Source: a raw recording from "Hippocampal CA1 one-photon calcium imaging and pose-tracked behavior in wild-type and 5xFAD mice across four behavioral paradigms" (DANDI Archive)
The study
A dataset of 201 sessions from 47 mice in three kinds of open field and a contextual fear task, some with saline or MK-801, made for asking how CA1 cells represent place, movement, objects and context across days, genotypes and treatments.

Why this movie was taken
It is one session of many, not chosen for what it shows. Wild-type male F35, 13 months old, freely explores a round 98 cm arena on day 1 of 3, with no injection that day. Dorsal CA1 is filmed through a GRIN lens; GCaMP6s brightens as calcium rises. Left: fluorescence, fixed contrast. Right: local dF/F above each pixel's 30th percentile, diffuse background removed, black 0 to white +32.6%; field-wide changes show only on the left. The 59.43 s clip starts 632 s into the session; 10 frames are averaged into each (about 0.34 s), blurring fast events. Pixels 2.29 µm. Video is motion-corrected and lossy (blocky texture); bleaching uncorrected. Behaviour, not visible here: speed mostly 8-21 cm/s until about 20 s, variable to 36 s, then mostly 1-6; rearing 26.0-27.0 and 39.6-40.1 s; centre zone 9.7-10.9 s; otherwise middle zone or wall.

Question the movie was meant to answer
Which CA1 spots change in fluorescence, when and where, and does this vary with the mouse's movement or position?

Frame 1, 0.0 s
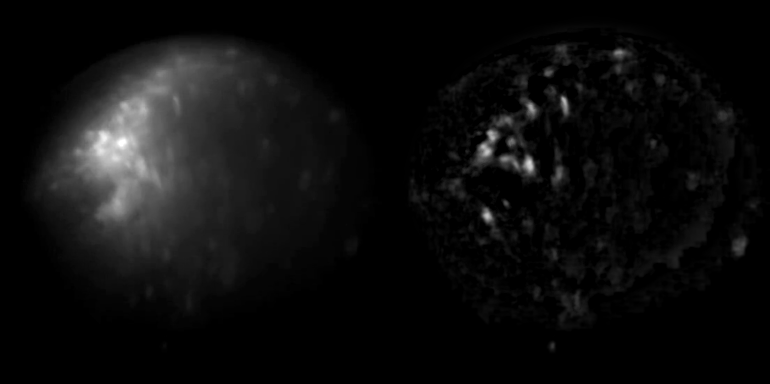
Cells of dorsal hippocampal CA1, probably mostly pyramidal cells, are being watched here while a mouse explores a round arena. The CAG promoter is not restricted to neurons, and in other work it labels some presumptive astrocytes too (PMC8426581), so cell type is inferred. Driven by CA3 and entorhinal input and held in check by local interneurons, pyramidal cells usually fire sparsely, often in short bursts when the animal crosses a cell's place field. Each burst opens voltage-gated calcium channels, and GCaMP6s reports the calcium rise with a decay that outlasts the spikes, typically by a second or more. The session asks which cells become active, and whether this follows movement or position.

At this moment a small subset of cells is above its own low baseline while most are quiet, as expected of a sparse code in a moving mouse. About ten compact or elongated spots stand out in dF/F, most within or beside the brightest patch of tissue, with weaker ones scattered toward the lens margin. Each is probably a soma, perhaps with some proximal dendrite, although one-photon light can merge neighbours. The patch's high raw fluorescence need not mean more firing; denser or stronger expression, better focus or overlapping out-of-focus cells could explain it, and would also make transients easier to detect there. One frame cannot show whether these cells are rising or decaying, or link them to place.

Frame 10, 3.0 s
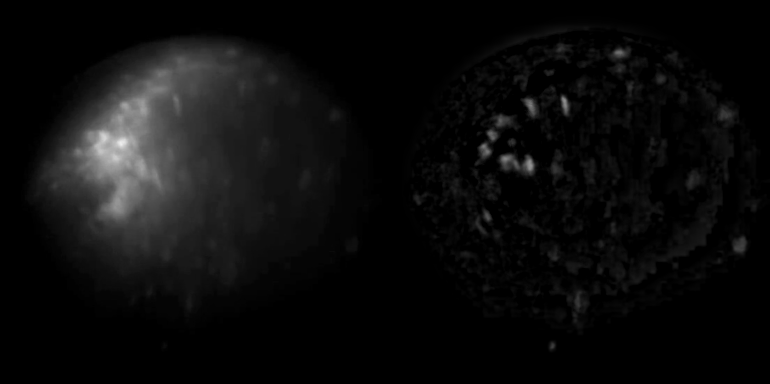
Most of the cells active at the start are settling toward baseline, while one small site below the main group shows a fresh calcium rise. There, between 0.0 and 0.7 s, a curved signal appears beside an already active spot, then both fade until only a faint trace remains at 3.0 s. A quick rise with a decay of a couple of seconds is what a short burst leaves in GCaMP6s, as calcium is pumped out and the indicator unbinds. The curved signal could be a neighbouring soma or a process.

The main group keeps the same members and dims slowly and unevenly: its outer cells lose more than the central pair and the elongated spot, and the spot at the far lens margin barely changes. Such persistence suggests lingering calcium or continued firing, but slow focus or baseline drift could contribute. The mouse is running, so place-field crossings are possible, but one event cannot show it.

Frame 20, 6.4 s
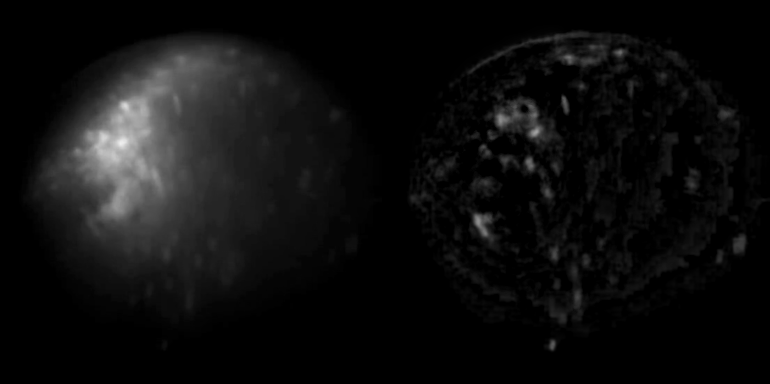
A different subset of CA1 cells is becoming active while the earlier group keeps fading. Along the upper edge of the main group, signal bridges two active spots by 4.0 s, spreads into a ring around a dark centre by 5.4 s, and gains a bright spot on its inner side by 6.4 s. At roughly 100 µm across, the ring is far too large to be one soma with a dark nucleus; it is probably several cells plus out-of-focus neuropil around a vessel, an unresponsive cell or a processing gap.

The lower site, nearly quiet by 4.7 s, rises again from 5.4 s, so the same cell or a close neighbour has probably fired anew. Meanwhile, the central pair dims.

Running up to about 21 cm/s, the mouse could have covered tens of centimetres, so a turnover of place cells is plausible but untested. As it speeds up after 4 s, the diffuse raw fluorescence of the dimmer tissue rises by roughly a tenth. This may be neuropil or out-of-focus calcium, but blood flow or depth motion could do the same. The rim of signal along the upper lens edge may be an edge effect of that brightening. The cells stay in place to within about 1 µm sideways, so lateral movement hardly explains the new sources; a change in focus could still add to the broad ring.

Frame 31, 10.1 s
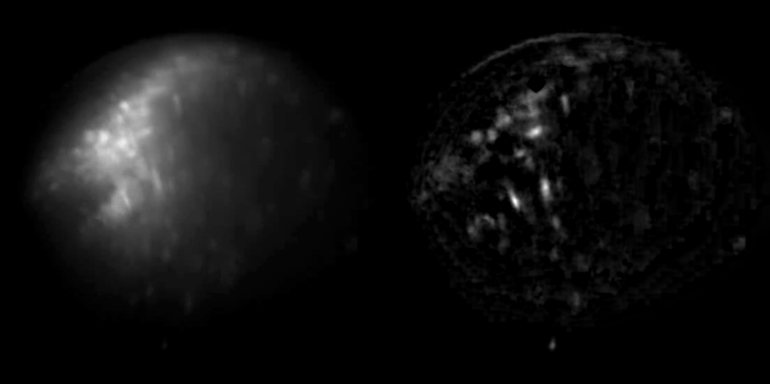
Individual CA1 cells are now taking over from the broad activity. An elongated source below the main group goes from barely detectable at 7.1 s to the brightest in the field at 7.7 s, stays high through 9.4 s and is only slightly dimmer at 10.1 s. That fast rise fits a burst; the plateau of about two seconds suggests further spikes kept recharging GCaMP6s. With its tapering tail it spans roughly 100 µm, so it is probably a soma plus a proximal dendrite. The lower site fades as this cell comes on.

A second elongated cell nearby rises sharply between 9.4 and 10.1 s, and two compact spots emerge on the group's outer side. The mouse entered the centre at 9.7 s, but one coincidence cannot establish place tuning.

The ring persists to 9.4 s while the lens-edge rim fades and returns, weakening the focus-shift explanation. By 10.1 s its dark centre is lost, arguing against a fixed vessel, while its inner spot remains active.

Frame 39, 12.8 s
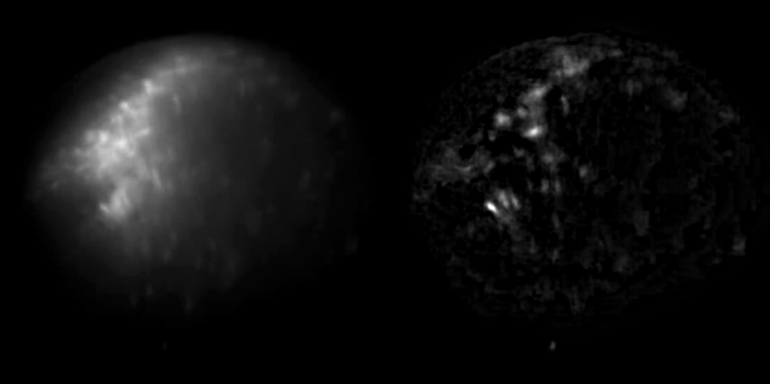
Activity passes within a small neighbourhood below the main group, from the two elongated cells to sources next to the first. Both cells dim steadily from 10.4 to 11.8 s, as expected once bursting stops and calcium is cleared. The second cell's rise and fall roughly bracket the centre visit (9.7-10.9 s), but the first was active before it, and one pass cannot show place tuning.

By 12.4 s two parallel streaks have appeared beside the first cell's remaining signal, and the outermost is the brightest source at 12.8 s. They are probably neighbouring CA1 cells or their aligned proximal dendrites, bursting afresh. However, the curved lower site vanishes in the same step and the lens-edge rim weakens by 12.8 s, so a small tissue or focus shift may contribute.

The ring's inner spot stays bright throughout, suggesting repeated firing or slow baseline drift. Diffuse signal near the upper lens edge strengthens gradually, more like out-of-focus neuropil than one soma.

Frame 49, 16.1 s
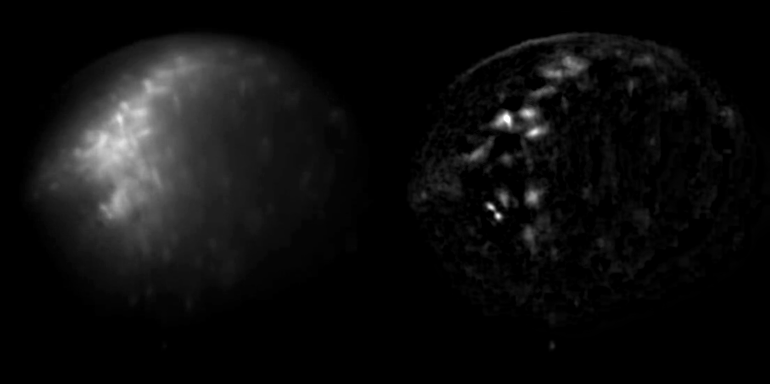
Several CA1 sources become active almost together, then diverge. Between 12.8 and 13.7 s, the outer and upper spots of the main group brighten sharply, roughly doubling, and the inner spot only slightly. As this starts, the brightest lower source gains a second lobe. The blurred upper patch resolves into separate compact sources, supporting the earlier reading of the ring as several cells. The upper-edge rim returns too, so a focus shift may exaggerate this joint rise.

The rim then persists while the sources follow different courses, which favours cell-specific calcium. The two lower lobes, about 30 µm apart, do not fade together: the first peaks near 13.1 s and loses more than half its signal by 16.1 s, while the second barely changes between 14 and 16 s. Unequal decay suggests two neighbouring cells rather than one soma and its dendrite. The outer and inner spots of the trio stay bright, suggesting continued firing, while the upper one dims.

Two blurrier sources, perhaps deeper cells, appear by 15.1 s: one strengthens to 16.1 s, the other fades. An oblique streak also grows beside the trio, probably a cell with its dendrite. The mouse is still running; place tuning remains untested.

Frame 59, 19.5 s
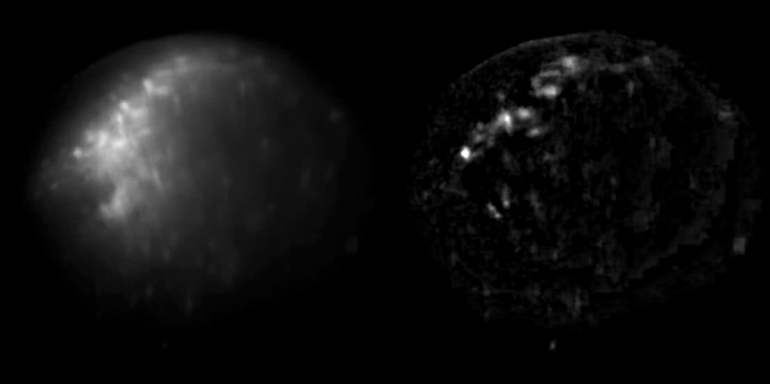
A CA1 cell at the outer end of the oblique streak becomes the strongest source while the lower neighbourhood falls quiet. Its compact signal is first distinct at 16.8 s, climbs to the top of the dF/F scale by 17.8 s and stays there to 19.5 s. It also stands out in raw fluorescence, so this is probably sustained or repeated bursting in one soma, though clipping at white could hide a slow decay. The streak dims as this soma brightens, so my earlier cell-plus-dendrite reading is doubtful: it may be a separate neighbour.

The paired lobes and blurrier lower sources fade over several seconds, slower than a single burst's clearance, suggesting tapering firing or baseline drift. In the trio, the outer spot persists while the inner one dims.

Along the upper patch, a new source appears by 17.8 s and strengthens to 19.5 s. At that point the upper spot revives and the lower pair changes shape, so a small tissue shift may contribute. Place tuning remains untested.

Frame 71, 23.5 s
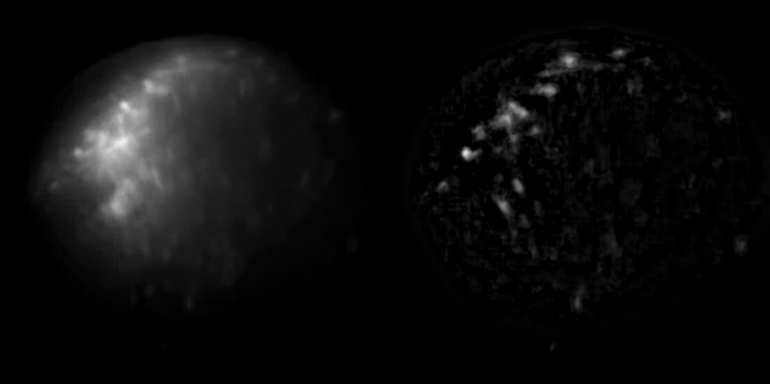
Two elongated CA1 sources below the main group become active together after their neighbourhood falls nearly silent. The earlier lower pair fades out by 21.5 s; the two sources are present at 22.2 s, stay bright at 22.8 s and dim only slightly by 23.5 s. The fast rise fits bursting in aligned cells or their proximal dendrites. Spots appear near the upper and lower lens margins in the same step, so shared drive or a focus change is possible.

The larger event is field-wide. Between 22.8 and 23.5 s the diffuse raw fluorescence falls, by about a quarter in the dimmer tissue, as the mouse slows to near 5 cm/s. Less neuropil or out-of-focus calcium during slower movement would do this, but blood volume, depth motion or light level could too, and this single label cannot separate them. The lens-edge rim fades and the trio blurs around the same time.

The soma at the outer end of the oblique streak stays prominent but has lost about a quarter of its peak signal since 18 s, so its calcium is slowly draining from a long burst. The streak shrinks to a separate spot, supporting two distinct sources.

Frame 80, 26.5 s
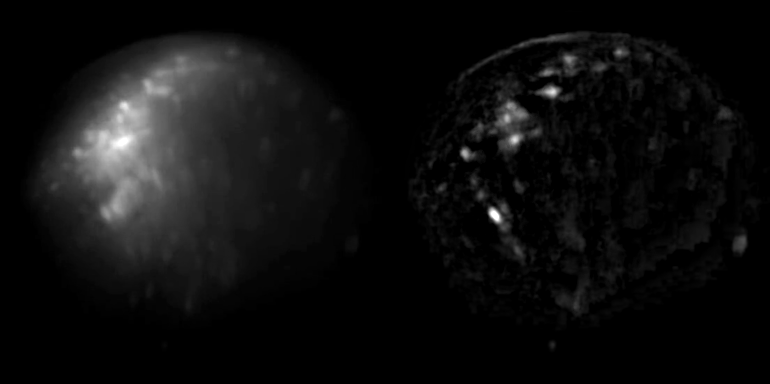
One CA1 cell below the main group begins a strong calcium rise just as the mouse rears (26.0-27.0 s), within a brightening of the whole field. Next to the fading lower elongated source, a compact spot appears at 26.2 s and becomes the brightest in the field by 26.5 s, with a raw increase at the same place. Few sources elsewhere rise comparably, which favours real calcium entry in this cell, but one rear cannot show tuning to rearing.

The diffuse raw fluorescence reaches a low near 24.8 s, when the dimmer tissue is at about half its 22.8 s level and the mouse moves at about 2 cm/s. It starts to recover at about 25.5 s, before the scored rear, and is still climbing at 26.5 s. The returning rim and margin patches probably belong to this field-wide change. It may reflect neuropil activity with renewed movement, but blood volume or depth motion are possible; the cells shift sideways by less than 1 µm.

The two elongated sources decline gradually from 23.5 s, as tapering firing would allow. At the lower end of the main group, a compact source grows from 24.2 to 25.5 s while the rim is weak, suggesting accumulating calcium from repeated spikes. The soma beside the group continues its slow decline and is near half of its peak by 26.5 s.

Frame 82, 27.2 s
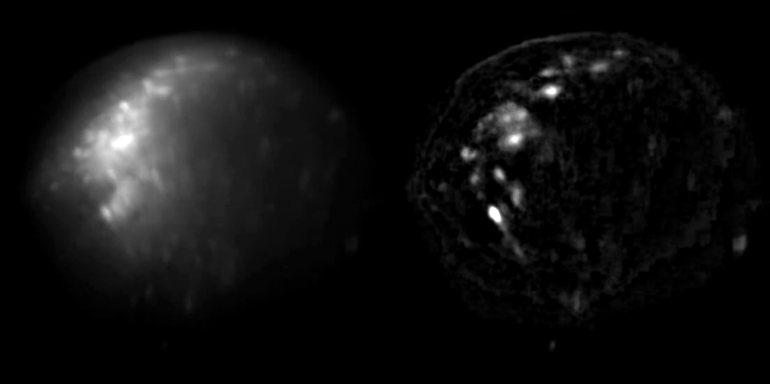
The CA1 cell that lit up during the rear holds its calcium high as the mouse comes down, and two sources between it and the main group join in. Its signal is at the top of the dF/F scale by 26.9 s and stays there at 27.2 s, with raw fluorescence rising at the same spot. The lens-edge rim and patches near the lower margin weaken over the same step, so this cell is not simply following the suspected tissue shift; a real burst is now more convincing.

A compact source absent at 26.5 s appears at 26.9 s and strengthens by 27.2 s, while an elongated neighbour grows from a trace. This staggered recruitment suggests separate cells bursting, perhaps under shared input, although refocusing after the rear could sharpen them.

The source at the lower end of the main group also brightens within its blur, and in raw signal, suggesting further spikes. Lingering calcium leaves their relation to rearing unresolved.

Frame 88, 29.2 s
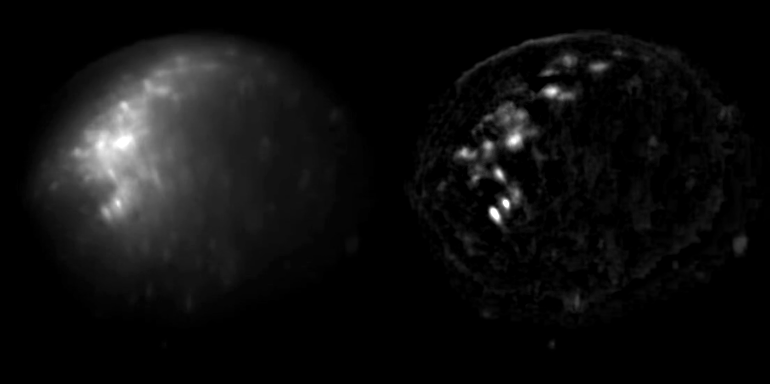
A new CA1 cell begins bursting right beside the cell that lit up during the rear, while that cell probably starts clearing its calcium. The newcomer, about 40 µm away, is a faint trace at 27.9 s, compact by 28.2 s and near the top of the dF/F scale by 28.9 s, with a matching raw spot. Its rise over about a second suggests repeated spikes accumulating in GCaMP6s. The rear-associated cell still looks saturated in dF/F, but its raw signal has dimmed and its tail fades, so clipping probably hides its decay.

Two more sources emerge at 28.2-28.5 s, one beside the main group's outer spot and one beside the bright upper spot. The lens-edge rim strengthens at about the same time, so focus may contribute, but the two sources recruited after the rear dim meanwhile, which favours cell-specific activity. These onsets come over a second after the rear ended, so they are unlikely to be direct responses to it.

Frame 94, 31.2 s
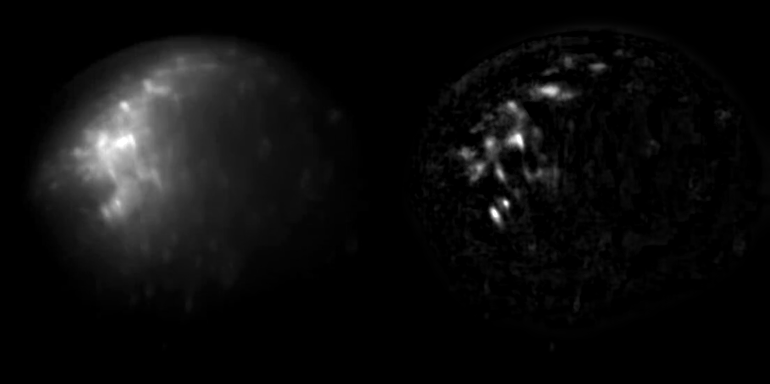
One CA1 source at the lower end of the main group probably gains an active partner, while the burst beside the rear-associated cell tapers off. Between 29.5 and 29.9 s, the rounded source turns into a brighter wedge, with the extra signal on the side away from the group's outer cells. The bright raw spot broadens the same way, so a neighbouring soma or proximal dendrite may have joined it. The lens-edge rim weakens in that step, so a tissue shift could also have reshaped it.

The newer of the two lower cells loses about 40% of its signal between 29.2 and 31.2 s, as calcium clearance allows. The rear-associated cell still looks near the top of the dF/F scale, but its raw signal shows that about half of its 27.2 s peak has gone. A steady loss with a half-time near four or five seconds is slow for one short burst, so some further spikes or a heavy calcium load are likely.

A diffuse patch beside the wedge grows from 30.2 s and is streaky by 31.2 s, with a thin line leading toward the wedge. This could be neuropil or dendrites, but margin spots and the rim fade together as the whole field dims while the mouse slows, so an optical change remains plausible. The upper bright source persists throughout.

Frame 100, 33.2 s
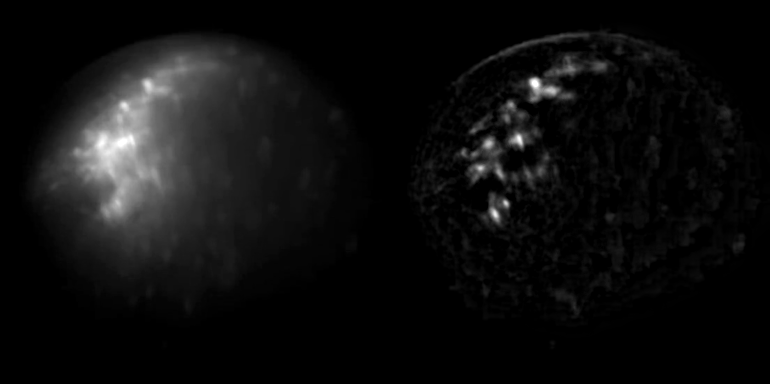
A CA1 cell beside the persistent upper source probably starts bursting, while the rear-associated cell and its neighbour keep losing calcium. The newcomer, roughly 40 µm from the upper source, is barely a trace at 31.6 s, distinct by 31.9 s and the brightest source in dF/F by 33.2 s, with a stronger raw spot at the same place. The older source dims as it rises, so these are probably separate cells. Its stepped climb over more than a second suggests repeated spikes. The lens-edge rim also returns from 32.2 s and strengthens again at 33.2 s, so focus may exaggerate the rise, but the opposite change next door argues against focus alone.

In the lower pair, both sources fade as a weaker lobe appears beside them at 31.9 s and persists; it could be a third soma, a dendrite or slightly displaced tissue. The wedge shrinks and dims slowly, as tapering firing would allow. The mouse's speed is variable here, and no link to these onsets is established.

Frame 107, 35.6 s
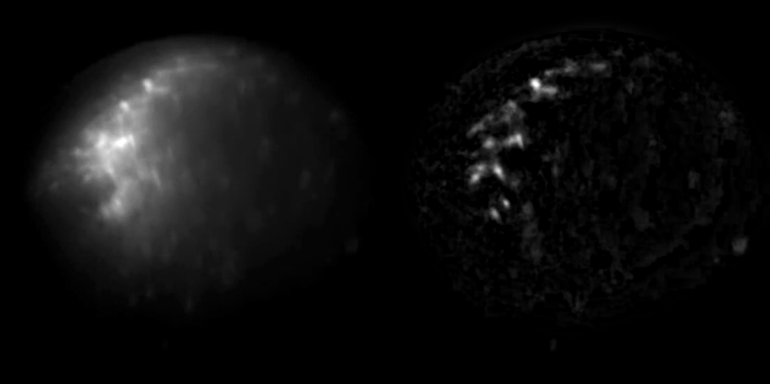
Calcium is draining from the lower pair of CA1 cells, while two sources just above them, on the outer side of the main group, become more active or better focused. The pair dims step by step from 33.2 to 35.6 s, the rear-associated cell and its newer neighbour ending near equal brightness and their weaker lobe almost gone. This continuing decay runs on both while the lens-edge rim is present and after it disappears at 34.2 s, so calcium clearance with little new firing explains it better than focus.

The two outer sources brighten between 33.9 and 34.9 s, then level off. A burst is possible, but the rim vanishes in the same step, the streaky patch fades and the wedge broadens toward the outer cells. The wedge has now changed shape twice as the rim weakened, so my earlier suggestion of an active partner is less secure.

The newer upper cell stays brightest and dims only after about 34.2 s, suggesting its bursting is tapering.

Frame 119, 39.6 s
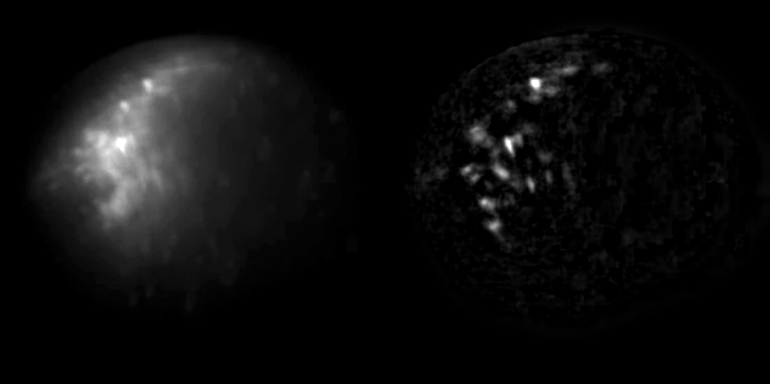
A CA1 cell on the inner side of the group produces a clear calcium transient as the mouse slows. It is distinct at 36.3 s, peaks at 36.9-37.6 s and has fallen to about 60% of its peak by 39.6 s, so clearance is under way but far from finished. A weaker neighbour appears at 38.9 s. The diffuse raw fluorescence of the dimmer tissue meanwhile falls by roughly a third between 35.2 and 37.2 s, so background and cell move in opposite directions.

By 37.6 s the wedge's outer half becomes a bright, tapered source with a matching raw spot, while its inner half barely changes. The rim is weak, so this supports two separately active sources in the wedge, making my earlier idea of a partner more credible again. The newer upper cell regains brightness at 38.9 s, so its firing had not simply tapered off.

The lower pair fades, and a blurred patch beside it yields to two compact spots by 39.6 s, when rearing begins. The lower one was already faintly visible at 38.9 s and clear by 39.2 s, so its rise starts before the scored rear; the returning rim means refocusing could sharpen both. Activity clearly continues at low speed; tuning remains untested.

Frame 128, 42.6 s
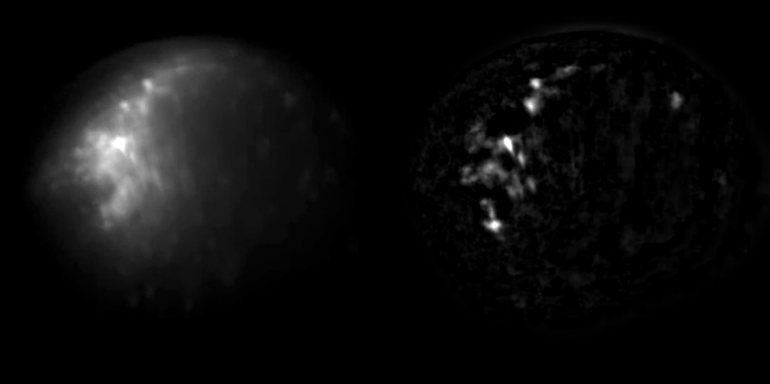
A CA1 cell below the main group keeps charging with calcium through the second rear (39.6-40.1 s), after a rise that began about half a second before it. The lower of the two compact spots brightens by 40.3 s, while a bridge grows toward the upper spot. The bridge may be a dendrite of the same cell or an aligned neighbour. The lower spot climbs again to a maximum near 41.6 s and is still bright at 42.6 s, after the lens-edge rim has faded, so repeated spiking explains it better than refocusing. Because it started early, the rear itself cannot have triggered it, although preparing to rear might have.

After the rear, onsets are scattered and staggered. An elongated source joins the inner side of the tapered one by 40.6 s. An isolated cell across the field is faint at 40.6 s, strongest around 41.0-41.6 s and dimmer by 42.6 s, as a short burst would leave. Another source, about 50 µm from the bright upper cell, appears between 41.0 and 41.6 s as that cell dims, favouring separate cells. It lies where a source was active at the start of the movie, so this may be the same cell firing again. Diffuse signal and reshaping in the main group at 42.6 s could be neuropil or a focus change.

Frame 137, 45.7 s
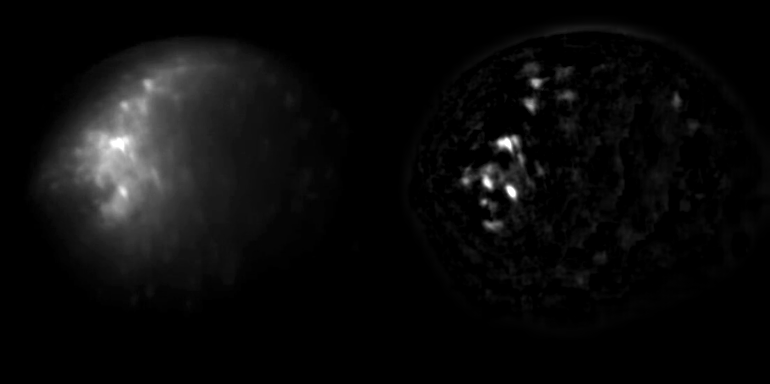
Two CA1 cells between the main group and the lower pair start bursting one after the other while the mouse moves slowly. The first is a compact signal within faint blur at 43.0 s, reaches the top of the dF/F scale by 43.6 s and stays bright to 45.7 s with a raw spot that is still growing, so repeated spikes probably load its calcium. The second, about 60 µm away on the outer side, emerges at 44.3-44.7 s and brightens through 45.7 s. Neighbours do not rise with them, which favours cell-specific drive over focus. In other work, CA1 cells can fire during pauses in sharp-wave ripples, but these averaged frames cannot identify such events.

The cell active around the rear dims gradually with its bridge, as calcium clearance allows. The isolated cell across the field fades more slowly than I suggested, so its burst may have been longer or repeated.

The wedge broadens by 43.6 s and gains an inner lobe at 45.7 s, when a spot also appears near the upper cells. The broad band at the lens edge grows as the whole field dims, so it probably marks that dimming rather than a new focus; with the sideways position of the tissue stable to within 1 µm, separate activity is at least as likely, though focus is not measured.

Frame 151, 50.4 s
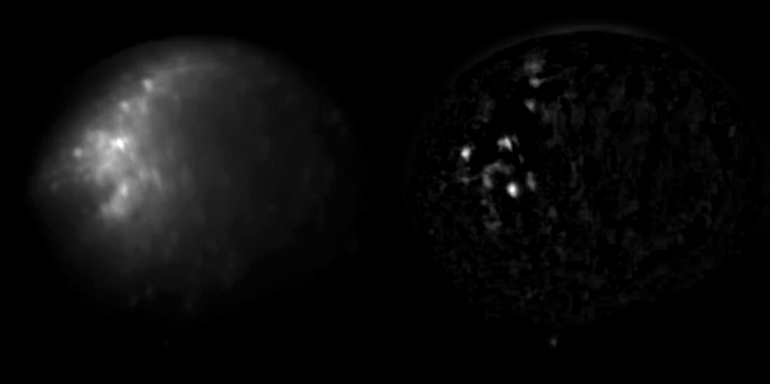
Calcium is draining from most of the recently active CA1 cells while two others become active, and both stand where a cell has been active before. The second of the two sequential bursters fades from about 47.3 s, leaving an arc of weaker signal roughly 70 µm across; that is too wide for one soma, so it is probably several cells or out-of-focus neuropil. The first looks very bright until about 49.7 s, but its raw signal has been falling since about 47.5 s, as expected once sustained spiking slackens. The wedge, upper cells and lower sources also decline, and the isolated cell across the field disappears.

On the first burster's inner side, about 50 µm away, a compact source is distinct by 47.3 s and then fades slowly; its position and shape match the cell that gave the clear transient near 37 s. On the group's outer edge, another appears by 49.7 s and strengthens by 50.4 s with a matching raw spot. It sits on the soma that was bright from 17.8 s, so the same cell has probably fired again.

Between 47.3 and 49.3 s the diffuse fluorescence of the dimmer tissue rises by more than half as mean speed goes from about 2 to 5 cm/s. Most cells dim through this rise, so background and cell signals are separable. A spot beyond the lower lens margin, outside the tissue, cannot be called a cell.

